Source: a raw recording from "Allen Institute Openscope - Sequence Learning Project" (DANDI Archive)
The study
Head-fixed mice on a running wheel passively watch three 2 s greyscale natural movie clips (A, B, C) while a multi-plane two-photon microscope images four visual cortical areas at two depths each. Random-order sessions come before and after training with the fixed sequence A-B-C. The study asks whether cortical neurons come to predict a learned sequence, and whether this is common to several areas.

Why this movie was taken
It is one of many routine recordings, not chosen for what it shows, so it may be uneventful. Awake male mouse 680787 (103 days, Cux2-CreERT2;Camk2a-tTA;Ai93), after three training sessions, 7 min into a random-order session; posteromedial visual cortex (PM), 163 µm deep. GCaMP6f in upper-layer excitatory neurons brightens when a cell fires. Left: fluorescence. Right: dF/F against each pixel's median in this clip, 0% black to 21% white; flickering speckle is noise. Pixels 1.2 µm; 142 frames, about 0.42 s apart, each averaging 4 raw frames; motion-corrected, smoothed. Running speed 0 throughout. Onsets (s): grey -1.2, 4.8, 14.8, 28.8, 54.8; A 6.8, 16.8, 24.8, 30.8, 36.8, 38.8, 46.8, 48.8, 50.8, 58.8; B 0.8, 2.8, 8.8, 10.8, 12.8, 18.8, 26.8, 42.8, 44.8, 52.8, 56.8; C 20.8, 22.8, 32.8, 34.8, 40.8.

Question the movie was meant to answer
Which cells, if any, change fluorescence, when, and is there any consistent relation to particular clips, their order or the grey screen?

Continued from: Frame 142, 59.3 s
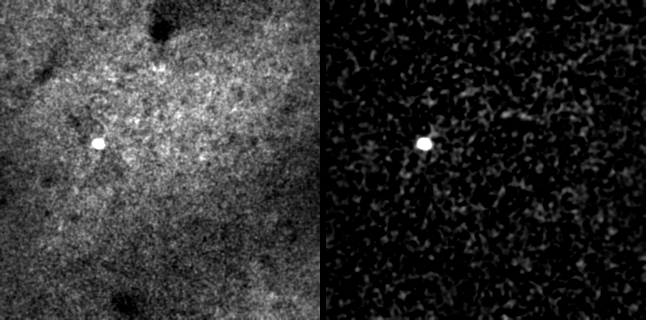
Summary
Layer 2/3 excitatory neurons in PM integrate input from other visual areas, thalamus and local neighbours. When they spike, calcium enters and GCaMP6f brightens for about a second or less. Activity was sparse, usually none to a few somata at once, but many came back at the same moment of the same clip. Three separated cells brightened 0.7 to 0.9 s into A (7.6, 25.6, 49.6 s and partly in other As); the brightly resting neuron burst 0.3 to 0.7 s into half the As. A lower-corner neuron fired as A ended. One neuron fired about 1.2 s into C (21.9, 24.0, 34.0, 42.0 s). A central neuron fired about 1.0 s into B (1.7, 3.8, 11.8, 19.8 s), and one beside the upper vessel around the ends of four Bs (10.9, 14.7, 29.0, 45.0 s). Others fired in grey, including a central group at 6.7 s and, at 30.3 s, the cell brightest at 21.4 s. Neuropil brightness fluctuated without a consistent link to clips; resting somata brightened with it and the vessel lumen did not, which gives no sign of depth shifts.

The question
Yes, for a few cells. Shuffling clip labels shows that A and C responses are stronger than chance over the whole field; B responses are not at that strict level, so the B cells are probable only. The lower-corner neuron fired at the ends of seven of nine complete As, after grey, A, B or C, and the C neuron in four of five Cs, after A, B or C. The A cells at 0.7 to 0.9 s responded in four to six of nine. Content therefore explains these better than order. Each response fails on some presentations. In V1, layer 2/3 cells likewise respond to movies in sparse episodes precise in time but variable in gain (PMC8397750). No order effect was established: the best A-to-B candidate responded at 8.8 and 26.8 s but not at 18.8 or 52.8 s. No grey-locked cell was found. In a recording of the same plane a week later, the positions of the upper-margin A cell, the C neuron and an upper-edge late-B cell again responded at the same phase of their clips; the late-A and brightly resting cells did not. One random-order session cannot reveal learning.

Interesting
First, different cells mark different moments of A: about 0.5, 0.8 and 1.9 s. I am fairly sure of the timing, to within a frame. This could let a small population represent time within a clip. All presentations of the session, with cells segmented and neuropil subtracted, would show whether cells tile the two seconds.

Second, partners in the A group fail independently, and several were weak in the As at 36.8 and 38.8 s. Adaptation, arousal or eye position could change the gain; the running speed was zero throughout, so running is not the cause. Pupil and eye tracking compared with response size would separate these.

Third, the process bright with its soma at 21.4 s suggests spikes invading a dendrite. I am fairly sure they belong to one cell, less sure of the mechanism. Faster imaging of soma and dendrite could show which rises first; a structural label would confirm the connection.

